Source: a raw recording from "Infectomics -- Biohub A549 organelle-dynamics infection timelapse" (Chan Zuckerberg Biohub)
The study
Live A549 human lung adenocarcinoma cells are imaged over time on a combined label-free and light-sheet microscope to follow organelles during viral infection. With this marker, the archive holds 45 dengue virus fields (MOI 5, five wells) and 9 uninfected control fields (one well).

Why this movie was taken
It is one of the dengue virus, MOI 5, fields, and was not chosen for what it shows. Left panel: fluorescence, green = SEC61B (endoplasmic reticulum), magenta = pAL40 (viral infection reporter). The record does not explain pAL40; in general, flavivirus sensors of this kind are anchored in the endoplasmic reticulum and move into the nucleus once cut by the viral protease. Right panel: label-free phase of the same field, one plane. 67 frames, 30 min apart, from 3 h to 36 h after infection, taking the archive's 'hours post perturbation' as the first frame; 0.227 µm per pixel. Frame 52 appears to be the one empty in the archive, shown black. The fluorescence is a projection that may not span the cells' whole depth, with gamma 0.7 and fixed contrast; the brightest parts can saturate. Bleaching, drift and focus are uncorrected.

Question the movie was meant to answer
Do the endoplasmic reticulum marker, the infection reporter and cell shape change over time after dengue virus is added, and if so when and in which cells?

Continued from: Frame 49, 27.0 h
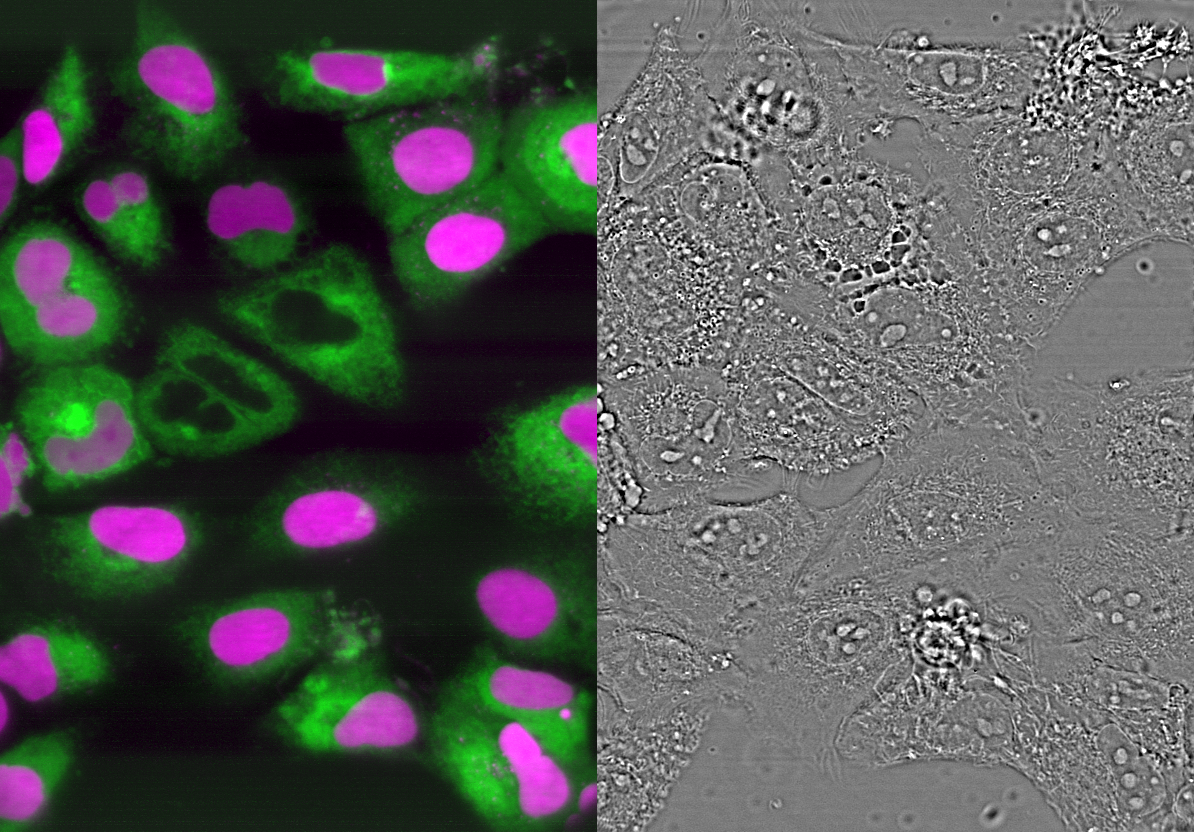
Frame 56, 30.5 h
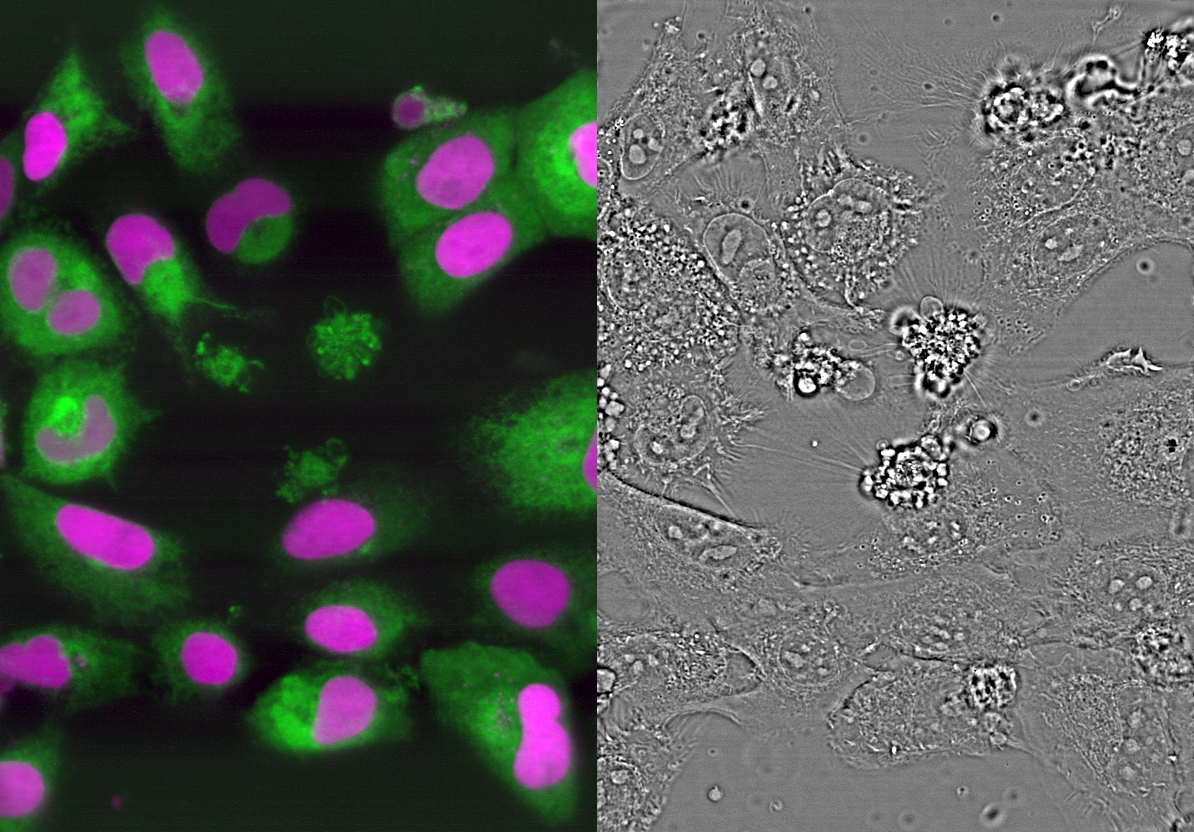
Cell death accelerates and now reaches the reporter-poor A549 cells, so pAL40 signal is not a guide to which cells die. One of the left reporter-poor daughters collapses into SEC61B-containing blebs at 28.0 h. Its sister stays spread until 30.0 h, then collapses by 30.5 h along with the right reporter-poor cell. These deaths hours apart favour two overlapping daughters over incomplete cytokinesis or fusion. Because their reporter was blind, they may have been infected, but another stress remains possible.

Two reporter-positive cells also die: one of the lower-right pair dims and blebs at 28.0 h, and the upper-right cell shrinks by 30.0 h and blebs by 30.5 h. Yet the surviving member of the lower central pair disperses its reporter by 29.0 h and forms two daughters with refilled nuclei by 29.5 h, so late reporter-positive cells can still divide.

In phase, a honeycomb of probable vacuoles rings the upper-central nucleus at 27.5–28.0 h, then clears by 30.5 h, indicating reversible stress. The small upper-left nucleus becomes smoother and brighter.

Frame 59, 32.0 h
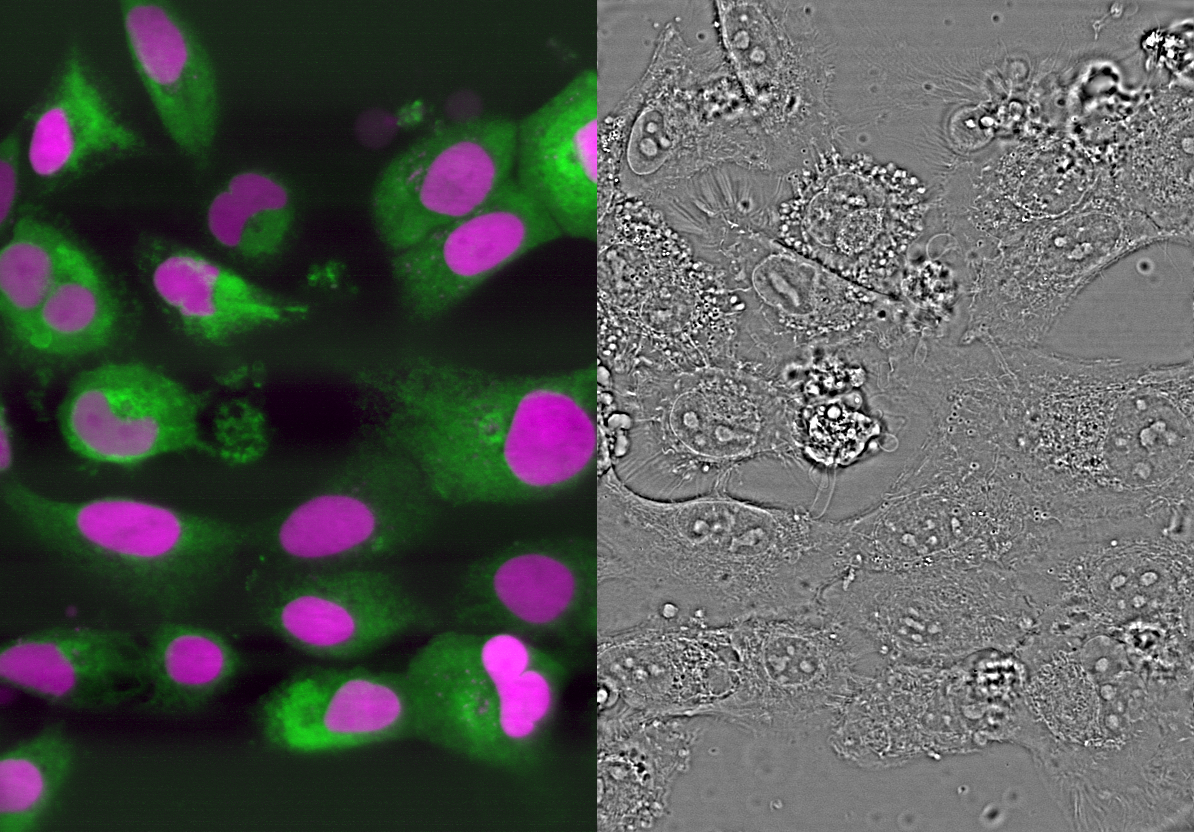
The A549 cells that collapsed by 30.5 h now break down further, with no clear new death or division. The upper reporter-poor remnant draws its blebs into a compact oval by 31.0 h. Its SEC61B then breaks into beads, and by 32.0 h only fragments remain as phase contrast fades, probably ER vesiculation followed by membrane failure. The lower remnant shifts beside another corpse and touches the left-edge cell; I see no engulfment. The dying upper-right cell leaves two dim pAL40 bodies flanking SEC61B debris, probably protein in swollen blebs rather than daughter nuclei.

Survivors are still reshaping. The left-edge ER mass loosens as its nuclear notch broadens, again arguing against a fixed viral compartment. The lower-right nucleus pinches into several rounded lobes while its cell stays spread, so this is extreme lobing or early fragmentation. The upper-central cell draws in and its small vesicles crowd around the nucleus in phase. It carried such vesicles long before the large honeycomb vacuoles appeared, so this is probably contraction rather than a second bout of vacuolation. A reporter-positive cell crawls further in from the right edge, showing that motility persists.

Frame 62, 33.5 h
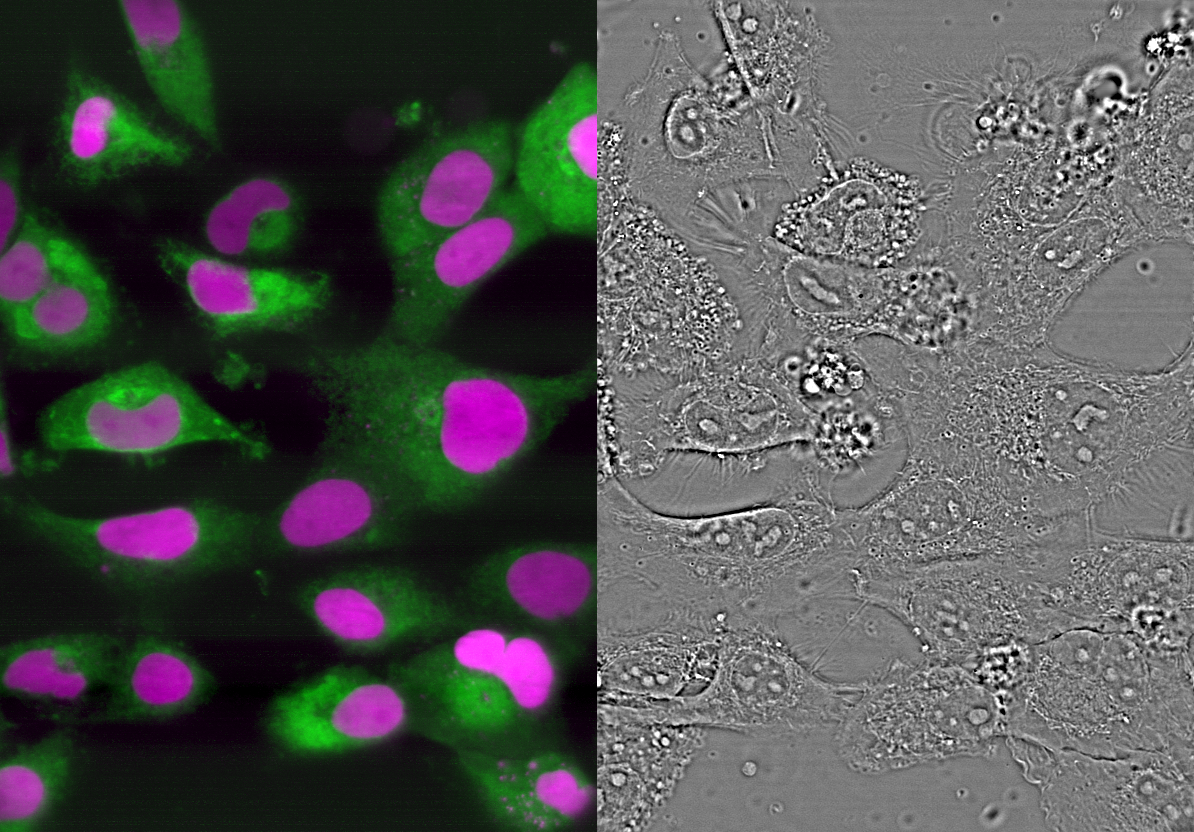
The surviving A549 cells keep moving and reshaping, and I see no clear new death or division. The lower-right nucleus rearranges its lobes from a vertical chain into a joined side-by-side pair around dense SEC61B, while its cell stays spread. This favours extreme lobing over apoptotic fragmentation, perhaps through ER or cytoskeletal pressure. The left-edge cell elongates toward the adjoining corpse as SEC61B regathers in its nuclear notch; the upper-central nucleus also curves around an ER-rich pocket. A small SEC61B ring persists beside the large central-right nucleus, against a slight indentation. It could be a vacuole, the centrosomal region or virus-remodelled ER; this marker cannot tell them apart.

The upper-right corpse keeps losing protein, as its two pAL40 bodies fade step by step until they nearly vanish. The lower reporter-poor remnant shows less SEC61B by 33.5 h, but phase still shows it whole where the tip of the left-edge cell touches it, so neither loss of its ER protein nor engulfment is established. Background fluorescence also drops at about this time, in uninfected fields too, so faint signals need caution. A reporter-positive cell with bright cytoplasmic puncta crawls in at lower right, while a cell-free gap opens in the lower centre, probably through margin retraction.

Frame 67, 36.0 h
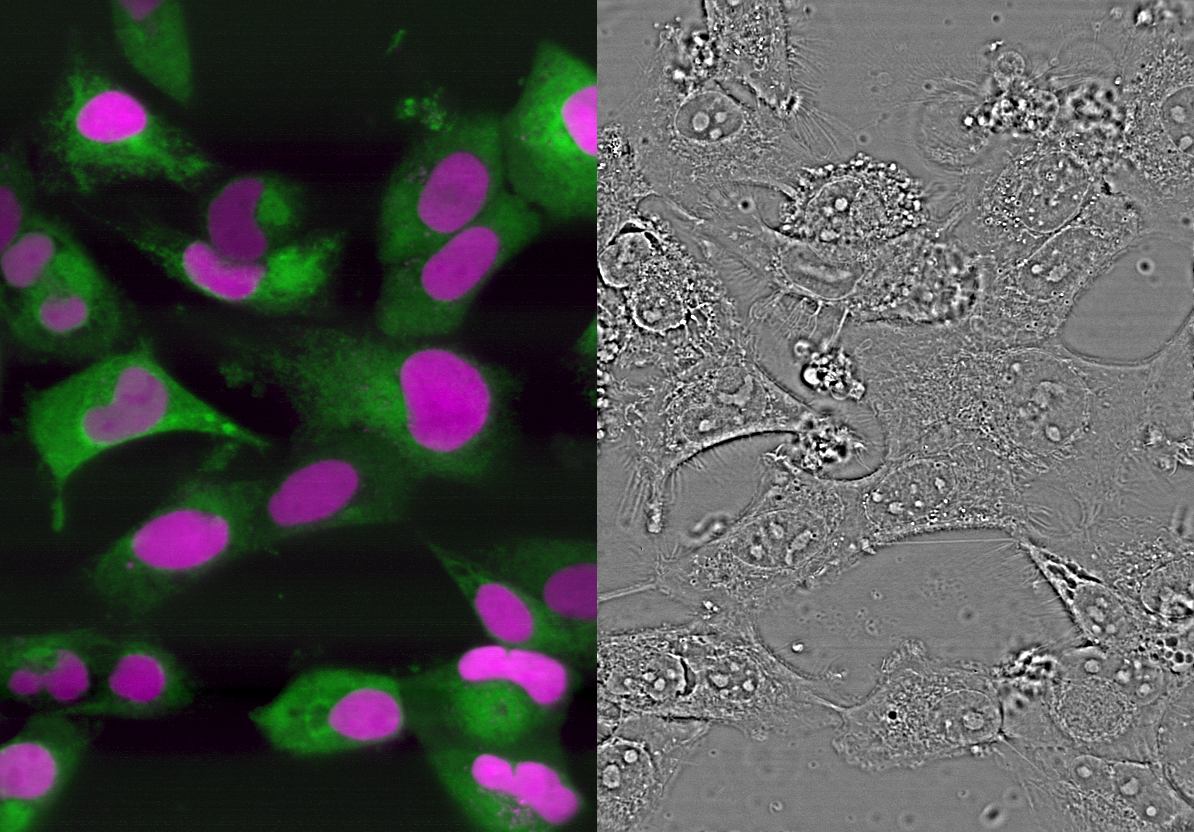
The surviving A549 cells show a new bout of vacuolation and keep moving, with no clear new division or death by 36 h. In the lower-right lobed cell, phase vacuoles at 34.5 h match SEC61B-free gaps along the cell edge at 35.0 h, then mostly clear by 36.0 h. This is probably reversible swelling rather than ER loss. Its left neighbour vacuolates too and pulls away, leaving a thin vacuolated tail, so margin retraction does explain the widening gap. The lower-edge survivor gains round ER gaps beside its nucleus.

The left-edge cell spreads its ER mass along new protrusions, and the central-right SEC61B ring fades into haze; neither behaves as a fixed viral compartment. The lower reporter-poor remnant shows SEC61B again at 35.0 h, so its ER protein had not dispersed at 33.5 h. In the upper-left corner cell, SEC61B that overlapped one end of the nucleus clears as the nucleus becomes a smooth oval. The small cell whose nucleus was once many-lobed crawls until that nucleus, still irregular, lies against the upper-central one. At the far left, two neighbouring nuclei shrink from 35.5 h as ER signal dims by about a quarter and phase outlines them sharply, perhaps early degeneration.

Overall, the first reporter switch passed the cytoplasmic level near 6 h and switching spread by 10.5–13.5 h, while death clustered after 23 h. Three uninfected fields, all from one well, show no reporter switching and no lasting corpses after 23 h, which favours infection as the cause of both.

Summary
Dengue must use the host ER to make and cut its polyprotein, so an ER-anchored reporter can reveal viral protease activity before a cell looks damaged. At 3 h, pAL40 lies mainly in the cytoplasm and SEC61B forms a continuous mesh. The first nuclear switch, at lower left, passes the cytoplasmic level at 6 h and reaches about four times it by 8 h. Most assessable cells follow by 10.5–13.5 h as their cytoplasmic haze fades, which fits cleavage and import if pAL40 works like related sensors; one such dengue sensor begins entering nuclei at about 8 h [PMC9640912]. Switched cells still crawl and divide. At mitosis their reporter disperses, then usually refills daughter nuclei within about 30 min, probably as already-cut protein is re-imported. ER and nuclei reshape, often reversibly, while cells stay spread. Shrinkage, blebbing and ER collapse begin at 23–23.5 h, recur at 25–27 h and cluster at 28–30.5 h, including in reporter-poor cells. Many bright cells survive to 36 h, some with transient vacuoles, and one reporter-positive cell divides as late as 29–29.5 h.

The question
Largely yes. Nuclei mostly darker than cytoplasm at 3.0 h are filled in nearly all reporter-bearing cells by 13.5 h, starting at 6 h at lower left. In three uninfected fields nuclei stay dark to 36 h even through divisions, while two other dengue fields switch similarly, so virus-independent import is unlikely. The central reporter-poor pair never switches, so its infection status is unknown. Overall SEC61B signal falls about as much with dengue as without, so it shows no bulk ER gain, but its brightest parts stay more concentrated in the dengue fields (about 2.8–3.2 times the median at 24 h, against 2.3–2.4), fitting the local ER masses that come and go here (18.0, 27.0 and 36.0 h). Early rounding is mitotic; cytopathic rounding and blebbing appear from 23 h. Lasting corpses build up in all three dengue fields examined and in none of the uninfected ones after 23 h, which favours infection as the cause of death. All controls come from one well, so this is strong association rather than proof, and reporter brightness does not predict which cells die.

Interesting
1. Reporter-positive cells keep dividing, and both daughters stay positive (14–15.5, 19 and 29–29.5 h). Protease activity therefore does not bar mitosis, and division may pass infection on. Growth may still suffer: uninfected cells cover about half as much area again by 36 h, while cover in the dengue fields does not grow, at least partly because cells die. I am confident of the divisions, less so of inheritance. Test: track lineages against controls and stain daughters for NS3 and double-stranded RNA.

2. Nuclei lobe around dense SEC61B, then often smooth; the left-edge ER mass loosens and regathers from 21.5 to 36 h. Pressure from ER or cytoskeleton could deform the envelope. The dynamics are clear, the cause is not, and uninfected cells also have lobed nuclei. Test: image lamin, tubulin and NS3 together, with nocodazole and a dengue inhibitor.

3. Honeycomb vacuoles edge the right reporter-poor nucleus at 25–26.5 h, ring the upper-central one at 27–28 h and fill the lower-right cell at 34.5–35 h, each mostly clearing within about two hours. Other dengue fields show them; the uninfected frames sampled show only isolated vacuoles. The upper-central and lower-right cells survive to 36 h, but the reporter-poor cell dies at 30.5 h, so vacuolation looks like recoverable stress that does not guarantee survival. Test: label ER lumen, endosomes and macropinosomes, and compare survival with controls.

